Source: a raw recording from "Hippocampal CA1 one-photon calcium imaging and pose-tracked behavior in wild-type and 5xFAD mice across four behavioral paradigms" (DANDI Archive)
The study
The collection (201 sessions, 47 mice) was made for asking how CA1 cells represent place, movement, objects and context across days, genotypes and treatments. It covers open fields and a contextual fear task; some groups were 5xFAD or received MK-801.

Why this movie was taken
It is one of many routine recordings, not chosen for its content. Wild-type female H11, 7 months old, freely explores a round 98 cm arena with a plain control floor, first of two sessions. GCaMP6s brightens as calcium rises in active neurons, imaged through a GRIN lens. Left: fluorescence, fixed contrast. Right: local dF/F above each pixel's 30th percentile, diffuse background removed, black 0 to white +13.4%; field-wide changes show only on the left. Pixels are 2.53 µm. The 59.44 s clip starts 385 s into the session: 178 frames, about 0.34 s apart, each averaging 10 raw frames, so faster changes are blurred. Rigid motion correction was applied; compression leaves blocky texture. The mouse is not shown. Scored rearing: 1.3-3.4, 25.9-26.7, 45.7-46.6 s. Centre zone: 0.0-0.1, 6.3-8.3, 18.0-25.9, 31.7-41.7, 56.1-59.4 s; otherwise mostly by the wall. Two-second mean speeds range from 2 to 20 cm/s. No stimulus is listed.

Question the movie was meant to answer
Where and when does local CA1 fluorescence change during free exploration, and does it relate to speed, rearing or position?

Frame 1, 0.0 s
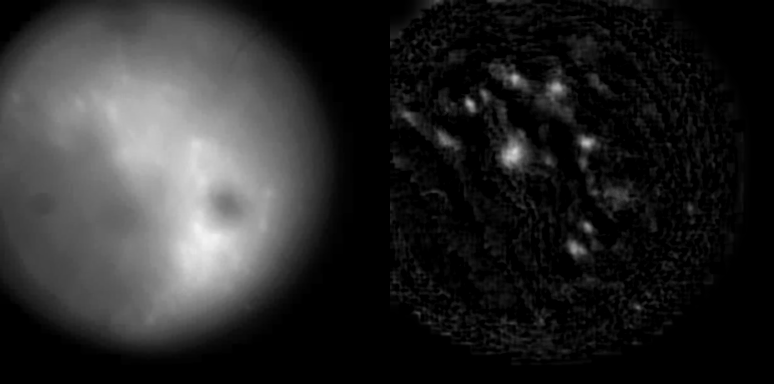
CA1 pyramidal neurons here form a thin, densely packed sheet of cell bodies, receiving input from CA3 and entorhinal cortex while local interneurons limit how many fire at once. When a pyramidal cell fires, especially in a burst, calcium enters through voltage-gated channels and binds GCaMP6s. The sensor rises over about a tenth of a second and decays over a second or more, so each bright spot reports recent spiking, not single spikes. In other studies, many of these cells fire in particular places, with running speed and theta rhythm modulating them; this recording asks whether such links appear during free exploration.

Activity is already sparse and distributed: about ten compact foci stand above their own baselines, mostly along the brighter oblique band of tissue, while most of the field is quiet. Foci a few tens of micrometres wide probably reflect single somata blurred by scatter. The broader, strongest one near the middle is more likely several neighbouring cells or out-of-focus cells. The band itself probably combines denser expression with better focus, and the dark round patch beside it may be a vessel or unlabelled tissue. The mouse is just leaving the centre zone, before the first scored rear, but one frame cannot show whether these cells are rising or decaying.

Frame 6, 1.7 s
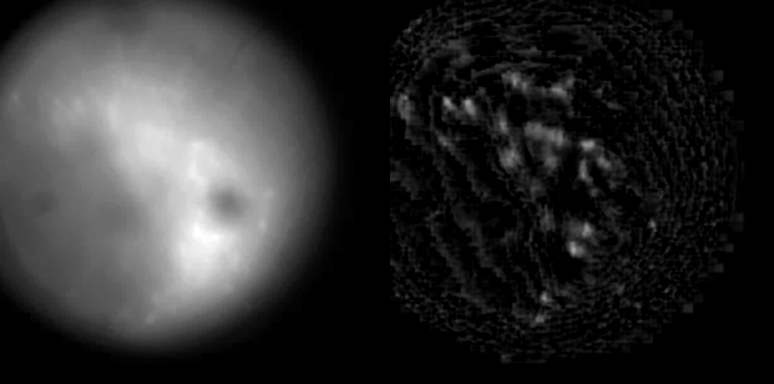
Activity is passing from one set of CA1 cells to another within the same strip of tissue. The strong central group fades steadily over about 1.5 s, as expected when firing stops or slows and calcium is pumped out while GCaMP6s releases it, so the first frame probably caught this group after its peak. One of the upper foci also dims. From about 1.0 s, a broader patch beside the fading group brightens and a new compact focus joins the nearby pair, while several other cells stay lit, probably through continued firing.

The raw fluorescence also rises by about 6% between 0.7 and 1.7 s, with its steepest step as the scored rear begins at 1.3 s. Tissue without active cells rises at least as much as the bright band, so this shared glow is not simply the sum of the cells seen; diffuse neuropil activity, blood volume or light collection could each contribute. The faint ripples that accompany it run through cell-free tissue, probably from compression of the changing background, and do not show the brain moving. One coincidence cannot say whether the rear, movement or a new position brought the glow.

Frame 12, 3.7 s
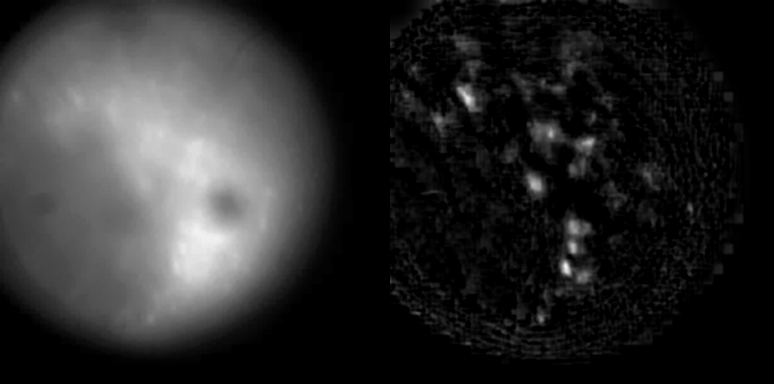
Individual CA1 cells switch on in staggered order during and just after the rear, while the shared background stays raised and then falls as the rear ends. A compact cell along the inner edge of the band rises from near baseline between 1.7 and 2.4 s, then stays bright through 3.7 s, longer than its rise and consistent with a burst followed by slow calcium clearance, or with further spikes. The lower cell of the pair below the dark patch peaks around 2.0-2.4 s and then dims. From 3.0 s two neighbours beside it rise, one becoming the brightest of that cluster. The central patch gains a compact core by 2.4 s, then weakens.

The raw glow remains about 3-6% above its level before the rear until 3.4 s and drops at 3.7 s, just after the rear's end, so the shared signal follows this rear more closely than any one cell does. An upper focus brightens by 3.7 s near an earlier pair that has faded; it gains raw fluorescence while the glow falls, so it is probably a neighbouring cell beginning to fire. Because local onsets span the rear and its end at 3.4 s, these cells do not act as one rear-locked group; changing position or head movement could equally recruit them.

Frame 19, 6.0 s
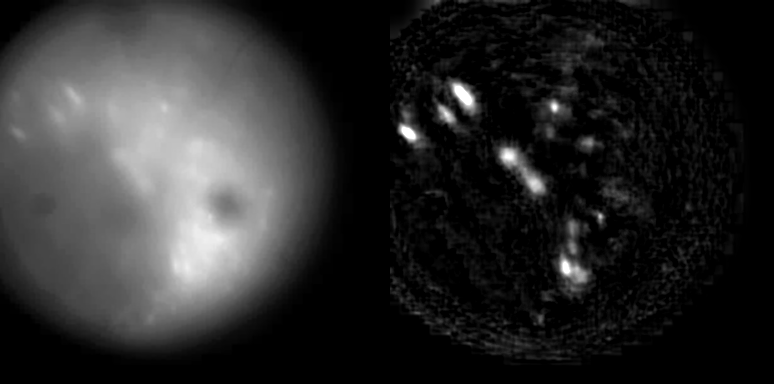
A new group of CA1 cells becomes active, and one earlier group fires again, while the central patch that was bright during the rear falls nearly silent. Most of these cells keep gaining calcium instead of flashing once. The upper cell that had just appeared climbs from about 4.4 s to the top of the scale by 5.4 s. A cell at the far edge, past the upper group, starts at 4.0-4.4 s and follows it, and their neighbour rises last, between 5.4 and 6.0 s. Rises of a second or more far exceed the sensor's own rise time, so these cells probably fire repeatedly, each burst adding calcium before the last is cleared.

Along the band's inner edge, the site of the strong group that faded in the first seconds lights up again between 4.0 and 5.4 s, within about 6 µm of its first position, so probably the same cells are bursting anew. The first inner-edge cell stays lit beside it and brightens again by 6.0 s. The lowest bright cell persists as those above it fade.

The raw background does not rise, so this recruitment is local. It follows the rear and precedes centre entry at 6.3 s, with the mouse averaging only 2 cm/s at 4-6 s. A run through successive place fields is therefore an unlikely cause, though cells could code the place where it sits.

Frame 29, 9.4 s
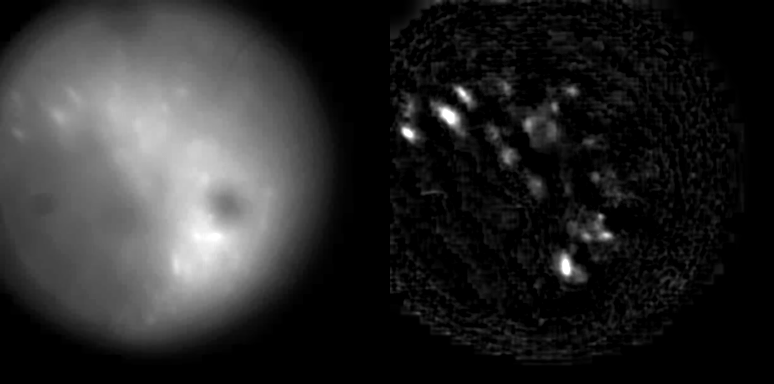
CA1 activity turns over cell by cell as the mouse crosses the centre zone (6.3-8.3 s) and returns toward the wall. Two neighbouring upper cells change places: one dims progressively, while the other, already rising at 6.0 s, is strong by 6.7 s and is the brighter of the two by 9.4 s. Such opposite changes side by side argue against a focus shift and suggest separate inputs to each cell. The two inner-edge cells fade together over about 2-3 s, probably as firing tapers off and calcium is cleared. The far-edge cell and the lowest bright cell remain lit across both zone crossings, so sustained or repeated firing is likely and neither simply marks the centre.

Small foci below the dark patch emerge from about 8.4 s, close to centre exit, and strengthen. A broad upper patch grows most clearly by 9.4 s, probably from out-of-focus cells or neuropil. Position may drive some of these changes, but one crossing cannot separate it from speed or heading.

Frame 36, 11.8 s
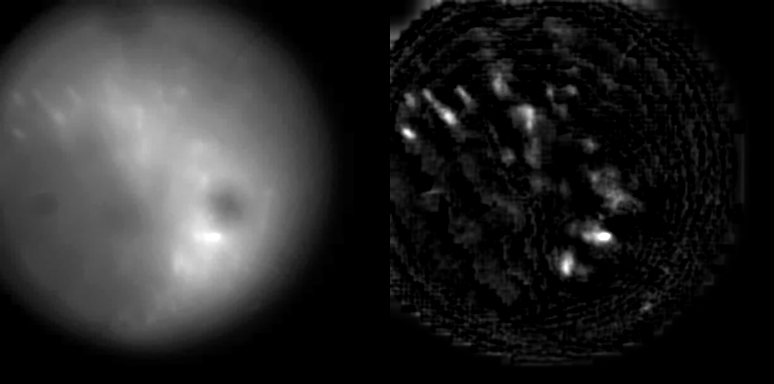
CA1 activity shifts toward the cells below the dark patch and into the central patch while the mouse sits nearly still by the wall, and fluorescence across the whole tissue sinks. One of the small foci noted at 9.4 s strengthens by 10.1 s and becomes the brightest of its cluster by 10.7 s, then holds near that level, suggesting renewed firing rather than a single brief burst. An upper focus switches on between 9.4 and 10.1 s, and a narrow core within the central patch jumps between 10.4 and 11.1 s. Both gain raw fluorescence as their surroundings dim, so they are probably newly firing cells. The strong upper cell and the lowest bright cell weaken over the interval, consistent with less firing and continuing calcium clearance.

The raw fluorescence drops by about 8% between 9.4 and 11.8 s over active and quiet tissue alike, as mean speed falls to 2 cm/s. Less summed neuropil activity, lower blood volume or weaker light collection could each do this; fixed tissue landmarks keep their relative contrast, giving no sign that focus was lost. A glow seems to appear over the dark patch, but its raw signal falls too, only less than the tissue around it, so it is not evidence of firing. No rear is scored here, and this single wall episode cannot establish place tuning.

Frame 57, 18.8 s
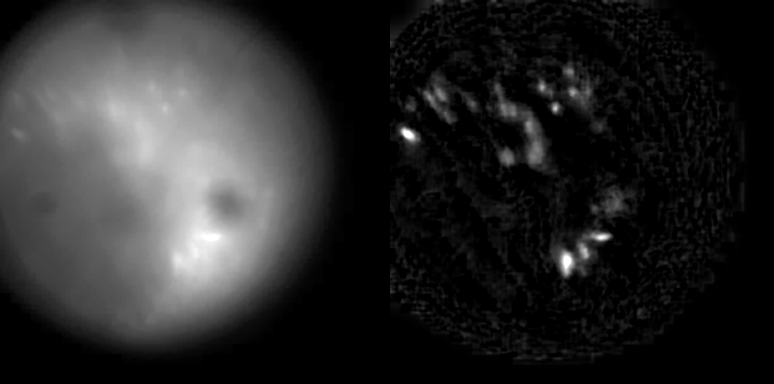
CA1 cells fire in scattered bursts while the mouse stays nearly still by the wall, and then several start together just before it enters the centre. The inner-edge site that was strong at 5.4 s jumps between 12.1 and 12.8 s, joined by a new site about 55 µm away; the earlier lower cell of that pair stays quiet. Both fade over the next few seconds, a fast rise and slow decay typical of a burst followed by calcium clearance. From about 16.1 s a broader strip beside them brightens, probably several overlapping cells plus neuropil.

The far-edge cell dims until about 14.8 s, then surges to full strength by 16.1 s; the lowest bright cell also dips and recovers by 17.5 s. These separate recoveries suggest repeated bursts rather than unbroken firing.

Between 17.1 and 18.1 s at least five upper sites switch on, four of them within about 110 µm of one another, and a cell beside the lowest one appears. All five upper sites brighten in raw fluorescence. Common input is plausible, and it begins before centre entry at 18.0 s, so crossing into the zone did not trigger it.

The shared raw glow bottoms out about 12% below its 9.4 s level around 13-16 s, while speed averages 2 cm/s, and recovers by 18.8 s. The apparent glow over the dark patch mirrors this dip without any raw brightening, so it does not report firing.

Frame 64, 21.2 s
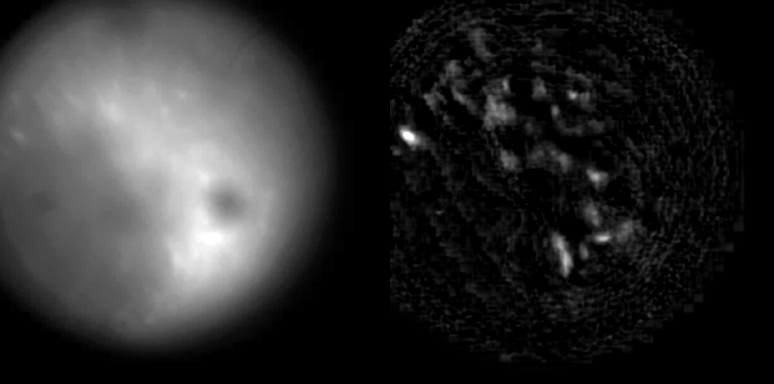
CA1 activity along the inner edge of the band winds down while the mouse is inside the centre zone, as neighbouring cells near the dark patch and below it take over. The broad strip that built up before centre entry shrinks to fragments between 19.1 and 20.5 s, so its cells and neuropil have probably fired less as calcium was cleared. The far-edge cell stays strong throughout, so it is probably still firing, and the decline is not uniform.

The lowest cell dims from about 18.5 s while a neighbour some 50 µm away switches on between 18.8 and 20.1 s, so together they look like a streak. The neighbour gains raw fluorescence while its surroundings hold steady, and other cells keep their places, so this is a change of active cell rather than tissue sliding. The small upper cells fade, consistent with clearance after their joint onset.

By 20.8-21.2 s the shared raw glow steps up by about 5%, with no rear scored. Over the same time a cell bordering the dark patch brightens well beyond that step, which supports local recruitment, and a second focus appears nearby. Centre occupancy alone does not explain these opposite changes.

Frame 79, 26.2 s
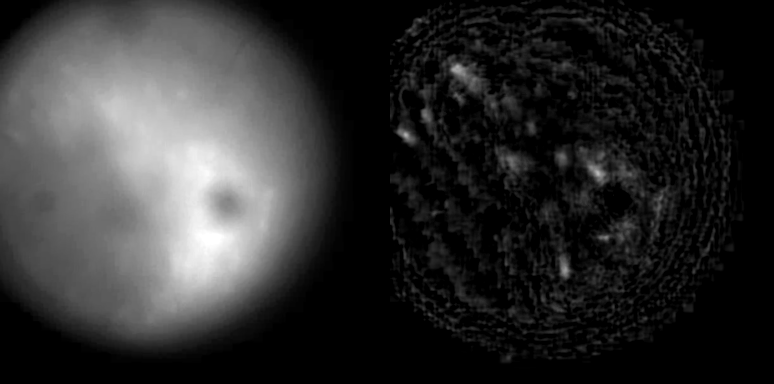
Two CA1 sites fire and then wind down while the mouse is still in the centre zone, before a shared change arrives with the rear. A site on the band's inner edge, above the lowest bright cell, jumps between 21.2 and 22.2 s and fades over about 3 s, consistent with a brief burst followed by calcium clearance. The cell bordering the dark patch, already rising at 21.2 s, gains again to a second peak near 23.2 s and declines only partly, so it probably fires in repeated bursts. The far-edge cell, strong for much of this clip, declines slowly from about 21 s and faster from 24.5 s.

An upper patch grows at 25.5 s, before the rear begins at 25.9 s. By 26.2 s the raw fluorescence has stepped up by about 7% across the field, and tissue without active cells brightens as much as the rest. This resembles the step at the first rear. Widespread neuropil activity, a blood-volume change or altered light collection during rearing could each cause it, and centre exit also occurs at 25.9 s, so these cannot be separated.

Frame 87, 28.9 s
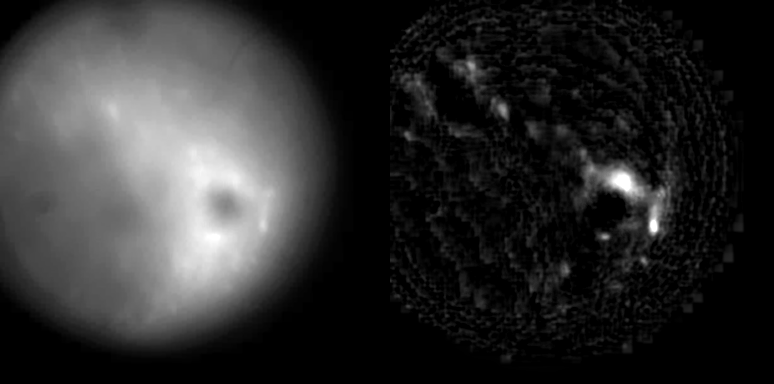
CA1 activity regroups after the rear ends at 26.7 s, as two sites beside the dark patch switch on together while the mouse is mainly by the wall. First, a compact cell below the patch brightens by 27.2 s and a cell along the band by 27.5 s; the band cell fades as another further up the band rises by 28.5 s, probably separate cells firing in turn. The far-edge and lowest bright cells weaken, consistent with calcium clearance.

Between 27.9 and 28.9 s, a broad source bordering the patch and a narrow one on its outer side jump, and both persist. Shared input could recruit them together, and the broad source probably contains several cells. Their raw fluorescence rises by roughly 20% and 15%, whereas a small residual shift across the patch's border could give only about 2%, so local calcium rises are much the likelier cause. The shared glow falls just after the rear ends and changes little during the jump, so this is not another field-wide rise, and its delay argues against simple rear-locked firing.

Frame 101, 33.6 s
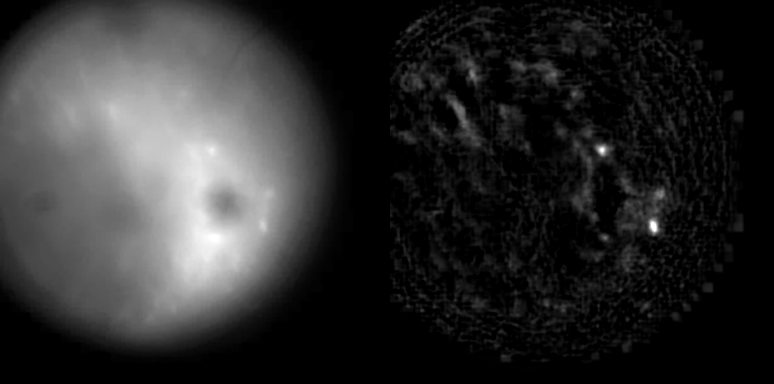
The two CA1 sources beside the dark patch separate as the mouse moves from the wall into the centre zone at 31.7 s. The broad source starts to weaken from about 30 s, falls fastest between 31.6 and 32.6 s and is faint by 32.9 s, as expected when a group stops firing and clears its calcium, while the narrow outer source stays strong, probably through repeated firing. They are therefore separate sources, even though they switched on together.

Several small foci between the patch and the upper band emerge by 30.6-31.2 s, before centre entry, probably individual cells with modest firing. Most dim by 32.9 s, but one, faint since about 30 s, strengthens from 32.6 s, after entry, and is compact and bright by 33.6 s, also standing out in raw fluorescence. That growth in place suggests renewed bursting; position or movement could drive it.

The upper band cell fades over the same period. A diffuse streak near it at 33.6 s follows the band's edge and cannot be assigned to one cell.

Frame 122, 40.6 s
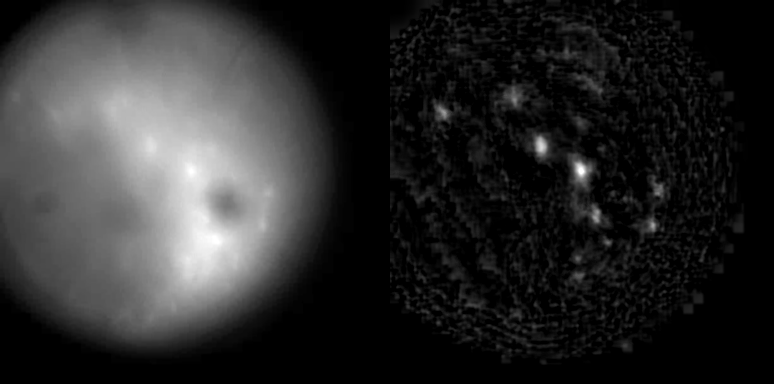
CA1 activity passes through several cell groups while the mouse stays in the centre zone, so occupying that zone does not hold one ensemble active. A broad source on the inner side of the dark patch, about 130 µm from the one that faded by 32.9 s, rises from 34.6 s, peaks near 35.9 s and fades by 39.6 s. A lower band site and an upper site then brighten by 36.9 s; the upper one peaks near 38.3 s. The compact cell that rose after centre entry and the narrow outer source decline over several seconds, probably as firing tapers and calcium is cleared.

The shared raw glow also climbs to a plateau around 34.9-36.9 s without a scored rear, nearly as high as during the rear at 26.5 s, so rearing is not required for it. The inner-side source rises well beyond that glow, so it is local.

Between 39.6 and 40.6 s, two compact cells along the band jump almost together, with a weaker one nearer the patch. Both strong cells also stand out in raw fluorescence as the glow recedes, suggesting local bursts, perhaps from shared input.

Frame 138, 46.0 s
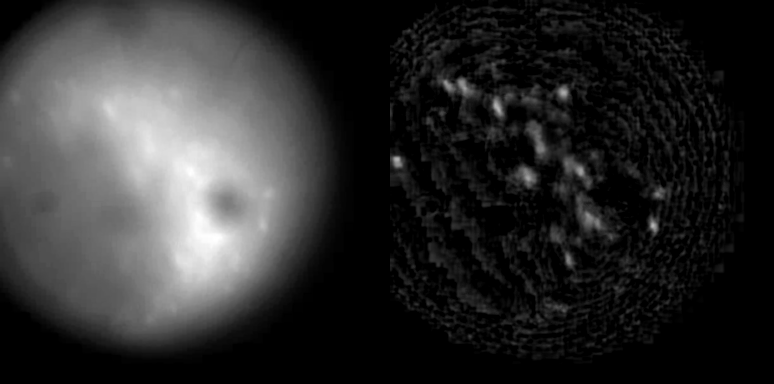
CA1 activity passes from the cells beside the dark patch to a scattered group further along the band as the mouse leaves the centre zone at 41.7 s and then begins to rear at 45.7 s. The weaker source near the patch that came on at 40.6 s grows into a broad one by 42.3 s, stays near its peak until about 44.0 s and falls to half by 46.0 s; it lies about 60 µm from the broad source of 35.9 s, so different cells probably contribute. Its growth over more than a second suggests repeated firing. Of the two band cells that jumped together, the one nearer the patch dims first while the other stays strong until about 42.3 s, so any shared input did not keep them firing equally.

Between 45.0 and 46.0 s, several upper sites, an inner-edge cell and a cell at the far edge brighten. The far-edge cell is about 75 µm from the one that was active earlier in the clip. The inner-edge cell is already faintly visible at 45.0 s, so its onset probably precedes the rear. At 46.0 s the shared raw glow steps up by about 4%, just after rear onset as at the earlier rears; the inner-edge and far-edge cells gain more than this, so they also report local firing.

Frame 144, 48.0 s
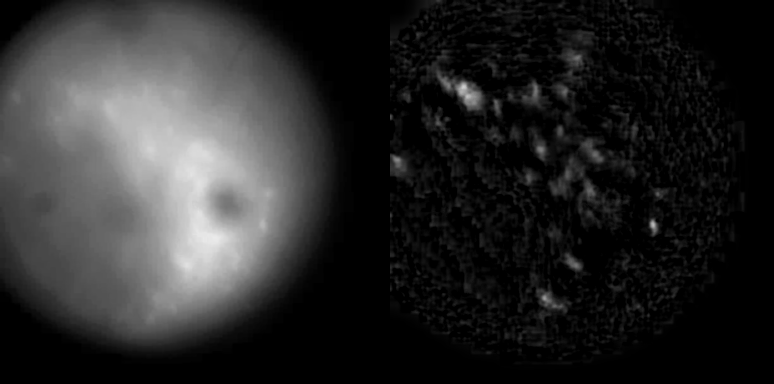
CA1 activity is redistributed as the rear ends at 46.6 s: one upper group and two cells below the dark patch gain calcium, while cells active at rear onset wind down. The group at the upper end of the band builds from 46.7 s to a peak around 47.4-47.7 s, a rise of about a second that suggests repeated firing. It is wider than one soma, so several neighbouring cells probably contribute. The inner-edge cell fades over the 2 s, as does the compact band cell beside the upper group, consistent with less firing and calcium clearance.

Below the patch, two sites strengthen from about 47.0-47.4 s, after the rear, and both are clear by 48.0 s. The narrow outer source persists.

The shared raw glow drops by about 6% in one step at 46.7 s, as the rear ends, so these gains are not a shared rise; the upper group brightens in raw fluorescence while the tissue around it stays lower. Opposite changes in neighbours and staggered timing again argue against one rear-locked ensemble.

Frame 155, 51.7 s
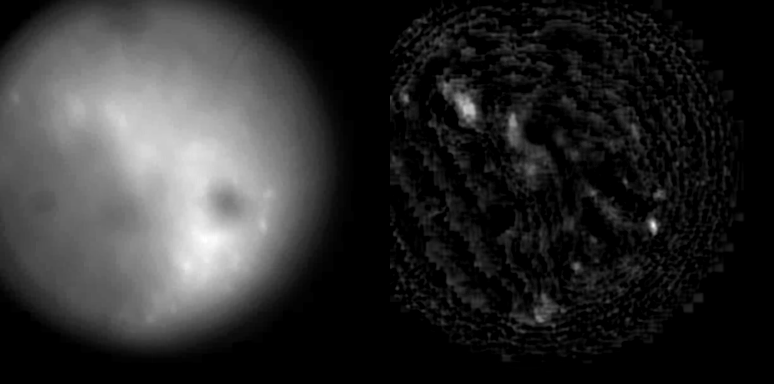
CA1 activity moves into the middle of the band while the mouse stays mainly by the wall with no rear scored, and a shared rise in fluorescence then comes on top of it. A broad source near the band's inner edge builds between 48.7 and 49.7 s, probably several neighbouring cells plus neuropil; it outpaces the tissue around it in raw fluorescence. A narrower source between it and the upper group appears by 50.4 s and is still lit at 51.7 s as the broad one fades, consistent with firing passing to other cells.

The two foci inward of the dark patch, clear at 48.7-49.4 s, decline, as do upper sites and the cells below the patch, probably through calcium clearance. The upper group stays active, but its peak moves about 30 µm along the band while the narrow outer source brightens in place, so a neighbouring cell probably takes over.

The shared glow builds slowly, then steps up by about 4% at 51.4 s, and by 51.7 s it is about 8% above its level at 48.0 s. Against a change this large, the lowest site's diffuse return is weak evidence of neuronal change. No rear is scored, so rearing is not required for such a rise.

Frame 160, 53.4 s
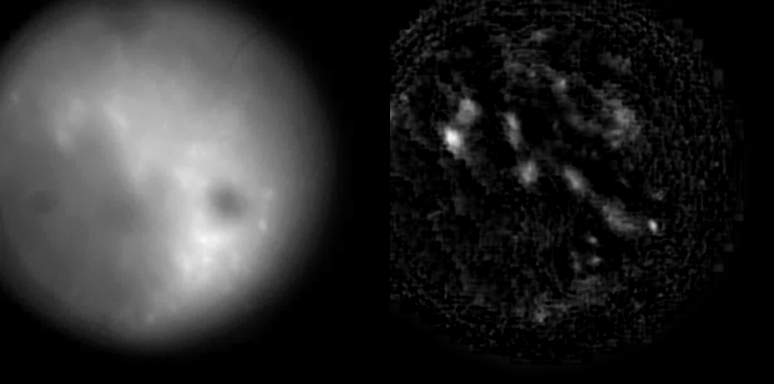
Separate CA1 cells switch on almost together along the band while the mouse stays mainly by the wall, with no rear scored and centre entry still almost 3 s away. Between 51.7 and 52.4 s, a compact cell beside the upper group and a source inward of the dark patch jump. The upper cell keeps gaining until about 53.1 s, probably through further spikes, whereas the source near the patch dims gradually, as calcium clearance after a shorter burst would predict. The mid-band site, fading at 51.7 s, regains signal and becomes compact, suggesting renewed firing. Its narrower neighbour stays lit, while the upper group weakens. A diffuse source outward of the band builds from about 53.1 s, so recruitment is staggered.

The shared raw glow peaks at 52.0 s and falls by about 8% by 53.4 s. The upper cell's raw signal climbs through this fall, beside a dimming neighbour, so its activity is local; common input to the first two sites is possible but unproven. The signal that seems to grow along the dark patch's border by 53.1 s is different: its raw fluorescence declines and only stays ahead of the faster fall around it, so it is poor evidence of firing.

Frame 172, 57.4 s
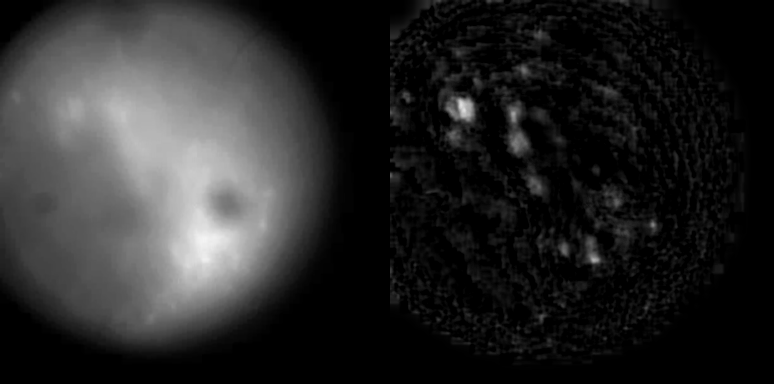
CA1 activity swaps between neighbouring cells along the band before the mouse enters the centre zone at 56.1 s, and cells below the dark patch join afterwards. The compact upper cell winds down from 53.4 s while the upper group beside it gains calcium, peaking around 55.4-56.1 s and staying bright. Repeated firing in one and clearance in the other explain these opposite changes better than a focus shift, and they start over 2 s before entry, so entry did not trigger them.

The diffuse source outward of the band peaks around 53.7-54.1 s and fades, as does the source inward of the patch; the long-lived outer source weakens too. The glow bordering the patch around 54.1-54.7 s appears only because its raw signal falls less than that of the tissue around it, so it does not show a firing group. Mid-band firing seems to move among adjacent cells: the lower site strengthens by 55.4-56.1 s, then one above it peaks near 56.8 s.

By 57.4 s two compact foci below the patch are clear, one rising from 56.8 s. Similar cells also rose near the wall, so centre tuning is unsupported.

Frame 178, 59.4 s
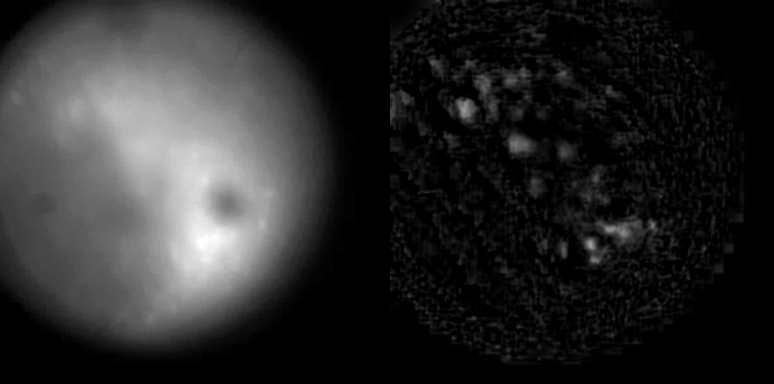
CA1 activity spreads into tissue below the dark patch as the mid-band and upper cells wind down, all while the mouse stays in the centre zone. The upper group dims slowly, as does the lowest mid-band site, consistent with less firing and calcium clearance. A site outward of the mid-band cells emerges by 58.8 s, peaks near 59.1 s and begins to dim, probably a short burst. The neighbouring mid-band site fades, then brightens and broadens at 59.4 s, suggesting renewed firing or an adjacent cell joining.

Below the patch, a strip grows from 58.4 s to the end, and the peak of the brighter focus moves to its upper part, probably a neighbouring cell. Raw glow also rises there and the upper raw foci soften, so shared activity or a focus shift may contribute to the strip and to the diffuse upper patches.

Across the minute, local ensembles turned over within both zones and around rears; so few visits cannot establish tuning to position, rearing or speed.

